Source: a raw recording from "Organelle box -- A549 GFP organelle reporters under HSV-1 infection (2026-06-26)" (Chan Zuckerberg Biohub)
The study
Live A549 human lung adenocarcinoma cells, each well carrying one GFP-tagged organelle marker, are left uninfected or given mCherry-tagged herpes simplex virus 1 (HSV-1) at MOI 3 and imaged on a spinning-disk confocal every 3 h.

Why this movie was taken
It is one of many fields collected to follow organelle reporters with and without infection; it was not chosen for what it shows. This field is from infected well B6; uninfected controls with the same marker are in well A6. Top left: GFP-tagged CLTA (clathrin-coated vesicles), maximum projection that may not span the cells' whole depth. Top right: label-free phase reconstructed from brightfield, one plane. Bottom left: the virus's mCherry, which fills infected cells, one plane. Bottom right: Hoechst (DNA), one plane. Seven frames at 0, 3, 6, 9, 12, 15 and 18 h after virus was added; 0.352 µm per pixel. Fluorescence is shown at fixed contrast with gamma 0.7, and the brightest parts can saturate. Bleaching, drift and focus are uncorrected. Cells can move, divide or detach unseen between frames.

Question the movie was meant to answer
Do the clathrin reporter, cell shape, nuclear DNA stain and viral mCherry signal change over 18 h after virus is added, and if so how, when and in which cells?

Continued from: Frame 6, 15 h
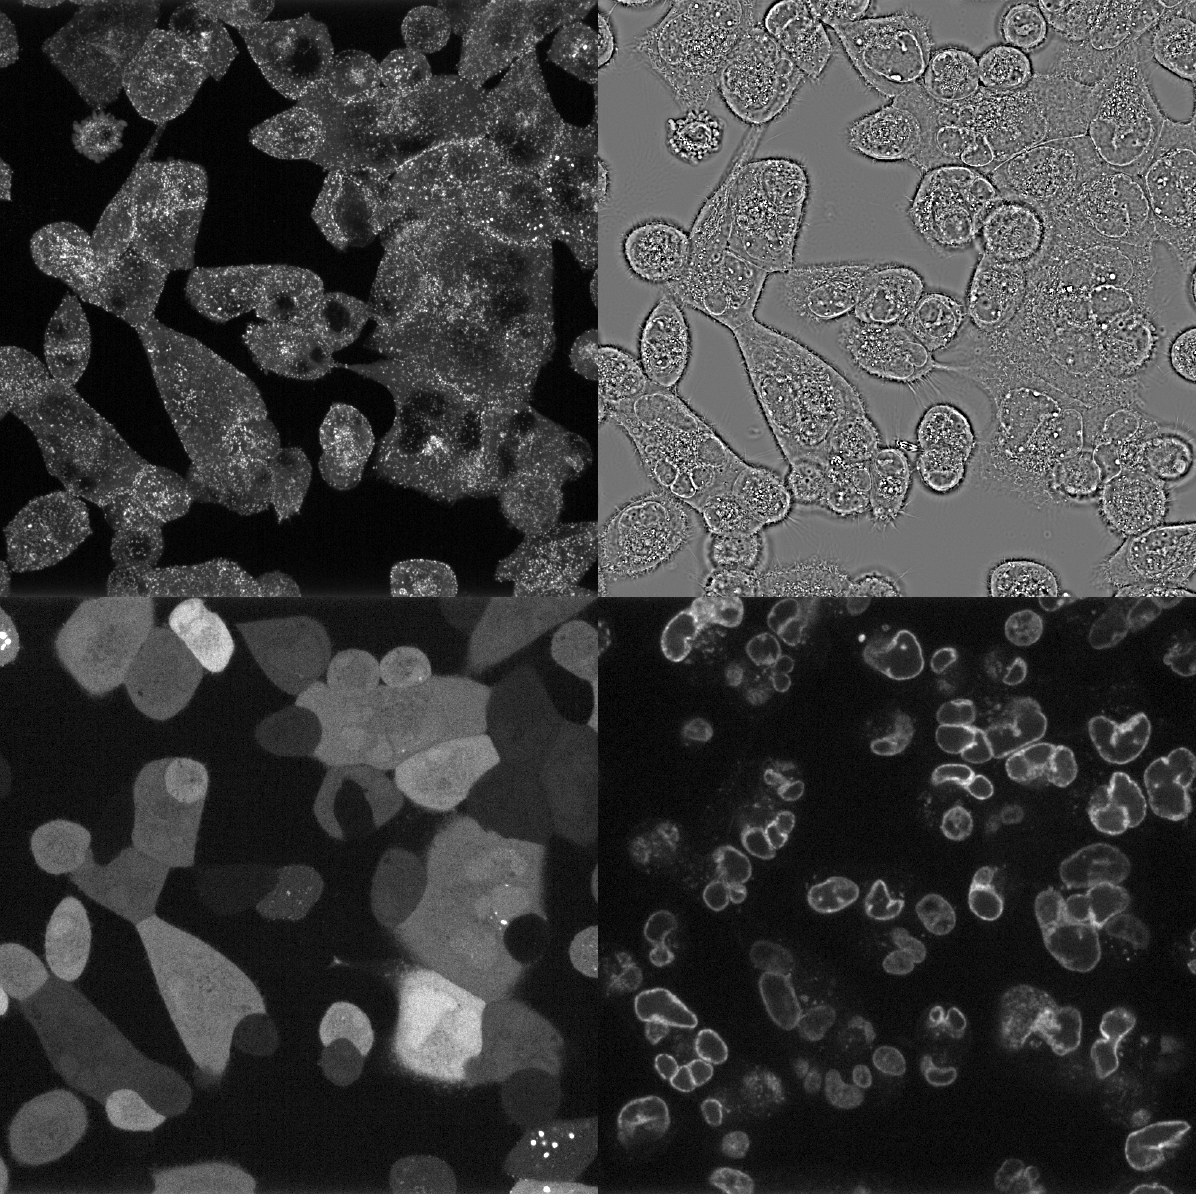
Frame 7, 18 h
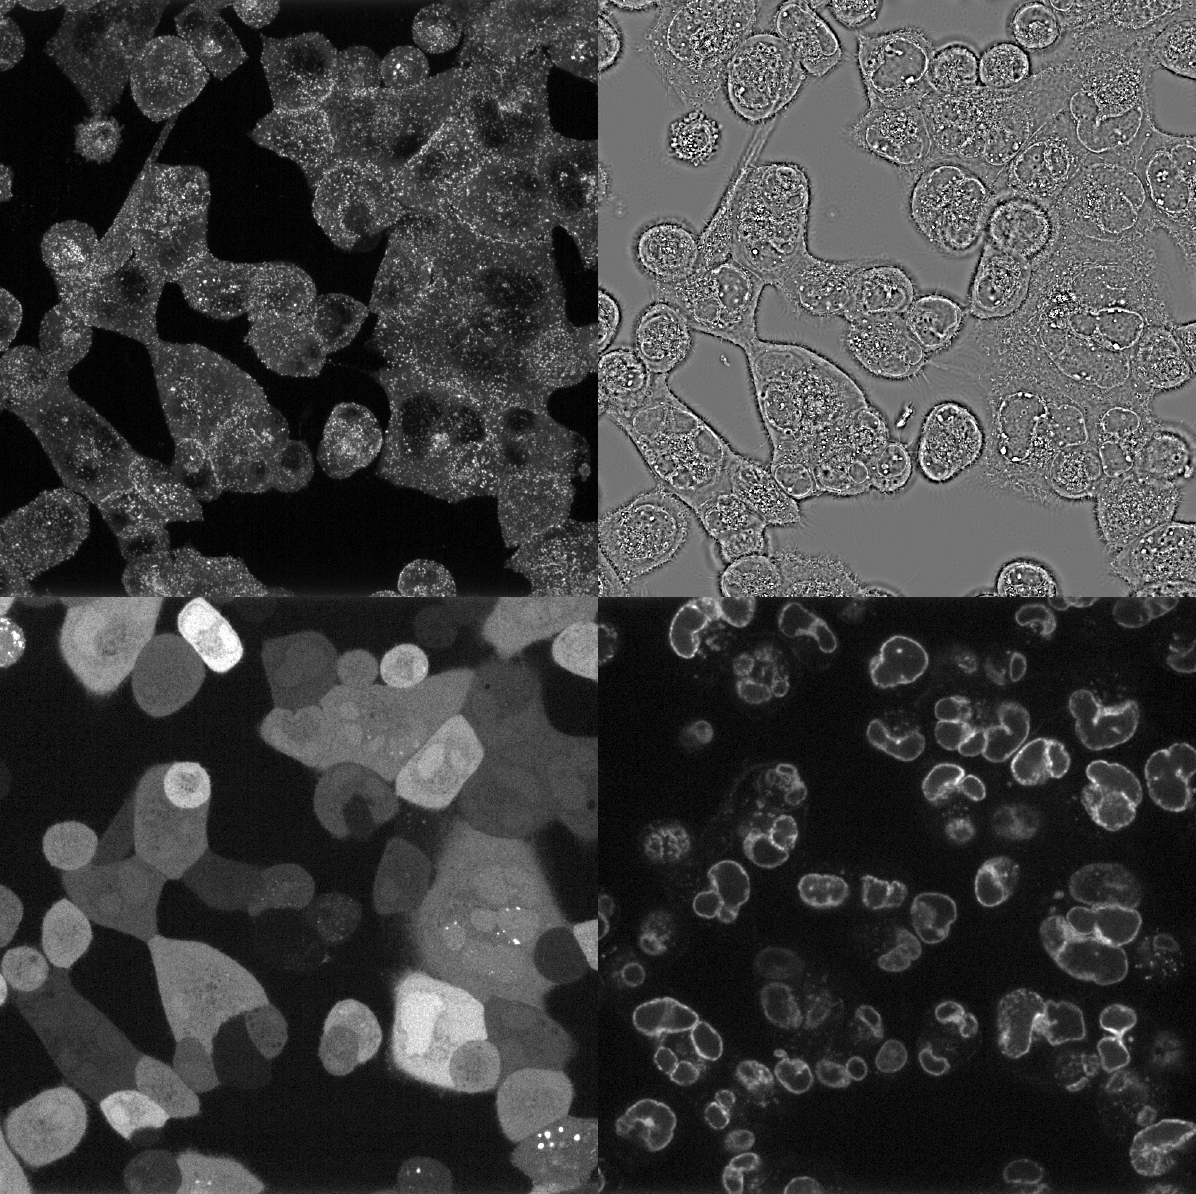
Late infection now reaches almost every cell: mCherry brightens a little further in several leading cells and appears faintly in central cells that were nearly dark, while the wedge-shaped cell has reached a plateau. The blebbing cell at the upper left stays dark, so it has made no detectable reporter.

A possible fusion appears in the upper island. The dim cell on its left flank, sharply bounded at 15 h, now shows nearly the same mCherry as the multinucleate body next to it, having risen almost fourfold while that body changed little. A clathrin-lined edge and a step in clathrin haze still separate them, however, and the body may instead have spread over or beneath its neighbour, so fusion is not established. Many other neighbours keep sharp mCherry steps, so fusion is not general.

Several bright cells still hold more mCherry in their nuclei than in surrounding cytoplasm. Reporter probably enters these chromatin-cleared nuclei while crowded membranes exclude it from the perinuclear cytoplasm; focus may exaggerate this. DNA rims around dim interiors persist.

Clathrin is mostly finely scattered, with about a third as many compact clusters as at 0 h; even the brightest lower-right cell's cluster has faded and loosened. Retraction remains stalled: one central cell now contacts the left island, and most cells stay attached.

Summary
A549 cells use clathrin to shape carriers at the plasma membrane and trans-Golgi/endosomes, membranes HSV-1 probably borrows for envelopment. At 0 h the sheet is nearly continuous, CLTA forms scattered puncta plus juxtanuclear clusters, and mCherry is absent. Retraction, slight at 3 h, bares about 8% of the field by 6 h, when one cell is clearly positive and its nuclei have DNA rims, then about a quarter by 9 h and a third by 12 h, where it stalls. Adhesion and actin are therefore probably altered before enough reporter accumulates to be seen.

By 9 h nearly twenty cells express mCherry, a third of them barely. Expression spreads to about thirty cells at 12 h and nearly all by 18 h, with large differences between neighbours that suggest staggered or unequal infections. From 9 h, and widely by 15–18 h, nuclei show thin DNA rims around dim interiors, consistent with replication compartments displacing chromatin. Compact clathrin clusters scatter in a few cells by 6–9 h and across the field mainly between 12 and 18 h, ending at about a third of their starting number. Coats persist while the membranes organising them probably disperse, much as the Golgi fragments at the latest stage of HSV-1 infection in other work (PMC7948757). Most visible cells remain attached at 18 h.

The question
Largely answered. All four readouts change. Cells retract from 3–6 h until 12 h, including many without detectable mCherry. mCherry is clear in one cell and marginal in two at 6 h, present in nearly twenty at 9 h and almost all by 18 h. DNA marginates first in the clear 6 h cell and in a left-edge cell that becomes mCherry-positive only by 9 h, then broadly at 9–18 h. CLTA clusters are lost only loosely in step with reporter: barely positive central cells lose theirs by 15 h, while the brightest cell keeps its own until it fades at 18 h.

The 0, 6, 9 and 15 h frames show this best. Three uninfected A6 fields spread, divide, keep their juxtanuclear clusters, and show almost no rimmed nuclei over 18 h, whereas another infected B6 field and one from well C6 repeat the retraction, rims and cluster loss. Attribution to infection is therefore strong for mCherry and chromatin and fairly strong for retraction and clathrin, although A6 cells started sparser. Rounding, projection and focus changes prevent a reliable estimate of total clathrin or coat number.

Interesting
1. Reporter level and nuclear remodelling separate. The lower-left multinucleate cell had rimmed nuclei by 9 h, yet ends about threefold dimmer than the wedge-shaped cell that matched it then. Its six or more nuclei equal those of two earlier neighbours, so fusion is plausible and may have diluted mCherry, or late expression may be limited. The mismatch is clear, its cause uncertain. Test with ICP8 staining, viral RNA imaging and frequent imaging with a fusion-defective virus.

2. Some bright cells at 15–18 h hold up to a quarter more mCherry in nuclei than in surrounding cytoplasm. Reporter may enter cleared nuclei, or be retained there, while membranes exclude it from cytoplasm. Moderate confidence, because one plane can mislead. Test with z-stacks, photobleaching recovery and a lamin marker.

3. Cells come to lie within the outlines of others. A bright round cell nested in a dimmer left-hand cell at 15–18 h was probably its separate neighbour at 9 h, and a crescent-shaped positive cell curves around a rounded, clathrin-poor cell that has its own small nucleus. That nucleus argues against a hole left by reporter exclusion. Engulfment and simple overlap remain open. Low to moderate confidence. Test with membrane-labelled three-dimensional imaging, ROCK inhibition and counts in A6.

